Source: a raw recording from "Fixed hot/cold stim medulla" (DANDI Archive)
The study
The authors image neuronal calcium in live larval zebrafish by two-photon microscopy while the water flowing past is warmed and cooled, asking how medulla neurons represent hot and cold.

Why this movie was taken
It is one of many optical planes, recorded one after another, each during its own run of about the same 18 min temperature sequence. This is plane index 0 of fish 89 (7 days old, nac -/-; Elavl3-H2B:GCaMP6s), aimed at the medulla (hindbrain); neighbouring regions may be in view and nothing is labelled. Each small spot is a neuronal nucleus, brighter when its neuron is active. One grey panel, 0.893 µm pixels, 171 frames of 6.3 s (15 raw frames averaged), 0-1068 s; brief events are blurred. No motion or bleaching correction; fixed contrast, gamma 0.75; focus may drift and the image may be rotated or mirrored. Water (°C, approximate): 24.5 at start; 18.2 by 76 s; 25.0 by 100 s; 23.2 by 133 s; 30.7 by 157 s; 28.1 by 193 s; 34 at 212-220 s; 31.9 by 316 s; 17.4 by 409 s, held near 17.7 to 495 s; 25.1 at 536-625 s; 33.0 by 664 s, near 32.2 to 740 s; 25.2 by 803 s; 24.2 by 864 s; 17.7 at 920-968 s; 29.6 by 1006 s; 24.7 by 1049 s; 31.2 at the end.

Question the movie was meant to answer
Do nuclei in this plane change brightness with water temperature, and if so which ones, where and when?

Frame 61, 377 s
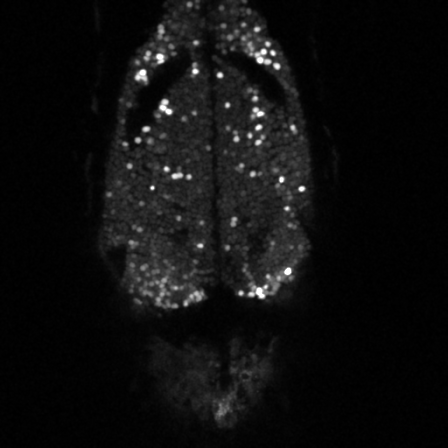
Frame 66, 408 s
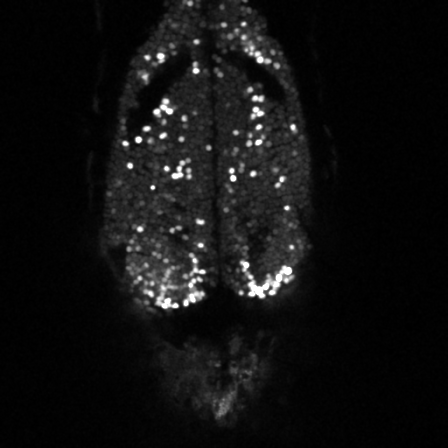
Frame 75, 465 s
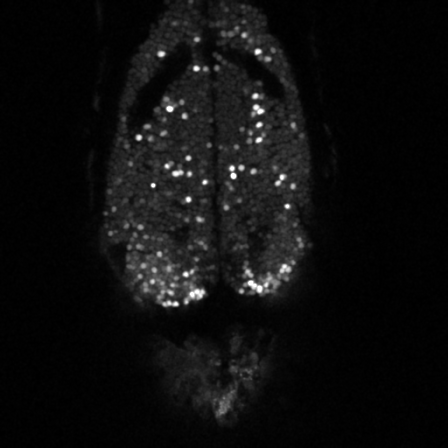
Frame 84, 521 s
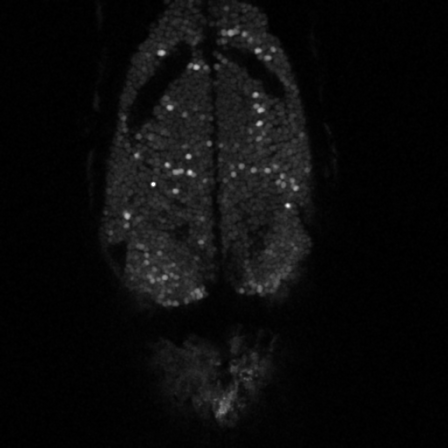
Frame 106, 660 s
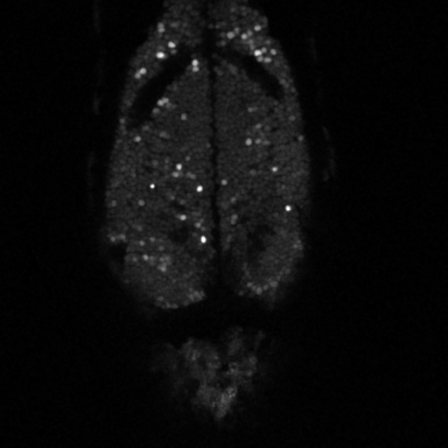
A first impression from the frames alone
Neighbouring medial nuclei appear to hand activity from one to the next as the water cools, in a repeated order. One nucleus is bright at 364 s (about 24 °C). By 396 s it is dim and a near neighbour toward the narrow end is bright. By 427-452 s that cell has faded and another nucleus, toward the lobes, is lit. The third cooling repeats the last step: the narrow-end-side cell is bright at 880-911 s and the lobe-side cell at 936-942 s. A cell close to the first position is also bright in the 25 °C hold at 547-609 s. The steps look larger than the small drift of the persistently bright reference nucleus. Inference: a small file of cells with different preferred temperature bands, or different phases of the cooling response, would be a finer code than on/off cold cells. The lobe-side cell is also visible at 760 s near 32 °C, so tuning is not simple.

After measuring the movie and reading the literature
Three neighbouring hindbrain cells take turns during cooling
In one larval zebrafish, three neighbouring hindbrain neurons lit up one after another during one long cooling of the water, and the last two repeated their order in one of two other coolings, but counts over six movies show no sign of a general chain of neighbours or of a reliable class of narrow-temperature cells.

The tests that matter most came out against the idea of a finer code passed between neighbours. Sequential firing among neighbour triplets was below the shuffled expectation in 6 of 6 movies, and the strict class of mid-band cells (8 of 1937 responsive nuclei) was no larger than circular shifts produce (6.8, p=0.36). Slow staircases, tail records and a z-stack, which would separate temperature level from phase, behaviour and focus, do not exist here.

What is seen is one real triplet. After registration, nuclei A, B and C keep fixed places beside the midline, and A and B, about 5 µm apart, are visible together at 377-383 s. In the long second cooling A peaks at 24.3 °C, B at 19.4 °C and C at 17.5 °C, each 13-16 times base. In the third, B (18.7 °C) again gives way to C (17.7 °C); A had fired about 100 s earlier, weakly. In the first cooling C is lit before and during B's activity, so B before C holds in 2 of 3 coolings. A plane-wide event just before may have disturbed the first. The positions step one way and then back, so there is no sweep.

The cells are not simple thermometers. B is silent on the slow rewarming through its own range. A is active in the 25.1 °C hold but almost silent on the 25.2-24.2 °C plateau after cooling. C fires in the cold and in bursts at 26-34 °C. No strongly correlated partner of any of the three (r>0.7) lies within 20 px; those of B and C are mostly across the midline, those of A are not.

Could processing produce this? The 6.3 s averaging and smoothing blur overlap by a frame or so but cannot create steps of about 30 s; the B to C step in the third cooling (13 s, two frames) is closer to that limit. The excerpt is the whole recording. Brightness comes from display images with fixed contrast; saturation was ≤1%. Dim local texture is stable across the sequence (0.86-0.93) but weaker against hot periods (0.57-0.72 for most states), so slow focus change is not fully excluded.

A looser mid-cooling label does repeat above base rate, and in fish 88 this depends on window limits. That fits, by inference, varied thresholds with adaptation. The nearest paper opened, mouse lamina I (PMC8374708), already reports cooling cells with varied thresholds that adapt. What remains new is one nucleus that falls silent while cooling continues, with a peak at 18.7-19.7 °C in 3 of 3 coolings. It was found by selection among many cells, and its mechanism is untested. The source paper was not found.

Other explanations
1. Fixed temperature bands gated by cooling direction (about 10%). For: B's three similar peak temperatures and silence on rewarming. Against: strict B-like cells do not exceed the circular-shift null (8 against 6.8); A is almost silent at 24.2-25.2 °C (820-864 s) and at 24.7 °C (1049 s); C has both a hot and a cold range; peak temperature does not repeat among main-plane band cells (rho 0.29, p=0.27).

2. Behavioural or motor state ensembles that follow temperature (about 10%). For: A fluctuates inside the constant hold, C's brief hot bursts, plane-wide events. Against: A's partner correlations inside the hold are weak (0.08-0.49). Cannot be tested: no tail record.

3. Focus shift or one drifting cell (about 3%). For: sub-nuclear z movement with temperature cannot be excluded without a z-stack. Against: A and B seen together; dim-texture correlation between A, B and C states in cooling 2 is 0.86-0.93, as within one state repeated later (0.82, 0.90, 0.93). It falls to 0.57-0.72 against a hot control period (0.80 for A's 25 °C hold), so some focus or background change over wide temperature spans is possible.

4. Direct excitation or inhibition between the neighbours (about 2%). For: A and C are hardly ever on together. Against: B and C together in cooling 1; C active without B in warm periods; neighbour triplets less sequential than chance.

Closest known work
Nearest: PMC8374708 (passages opened), mouse lamina I projection neurons. Same: cooling cells with varied thresholds (23±5 °C on average) that adapt during stable cold. Differs: spinal mouse cells, fast ramps, no cell described in those passages that switches off partway through continued cooling, no sequence. What is left as new is one nucleus (B) that does so in the second cooling and in the third as the ramp ends.

PMC9946826 (passages opened), mouse posterior insula. Same: transient and sustained cooling cells, cells responding to both cool and warm (like C), salt-and-pepper arrangement. Differs: cortex, brief stimuli, no intermediate band in those passages.

PMC4843090 (opened): insect review; the passage retrieved concerns antennal receptors and is not informative here.

Larval zebrafish heat-circuit papers known from memory could not be retrieved and were not tested.

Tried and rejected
Single cell moving: rejected.

Focus change: not supported within cooling 2, not excluded over wide temperature spans.

Local chain: came out against. Sequential near triplets against label shuffle: 88/485 (206±15), 366/1020 (438±39), 354/1076 (437±31), 609/1797 (836±56), 485/1682 (610±41), 193/638 (251±24). Neighbours are more alike in timing than chance. Order kept in near against far pairs: 60/75 vs 1813/2501, 161/264 vs 7038/9677, 215/336 vs 10097/14807, 179/370 vs 9690/16382, 310/402 vs 21060/26822, 151/177 vs 9903/12170; no consistent near advantage, pairs not independent.

Strict band class: not above the circular-shift null.

Peak-temperature repeat among band cells: not significant in main (rho 0.29) or fish 88 (0.31, p=0.175), significant in planes 4, 5, 10 and fish 62 (0.50-0.72).

Ramp-profile matching between coolings: mean r negative (-0.19 against null -0.30 in main).

My first submission said A's group spans both halves; the count (1 of 8 in the other half) does not support that, and I have narrowed it.

Cannot be run: staircases to separate level from phase, tail movement, z-stack, cell matching across planes.

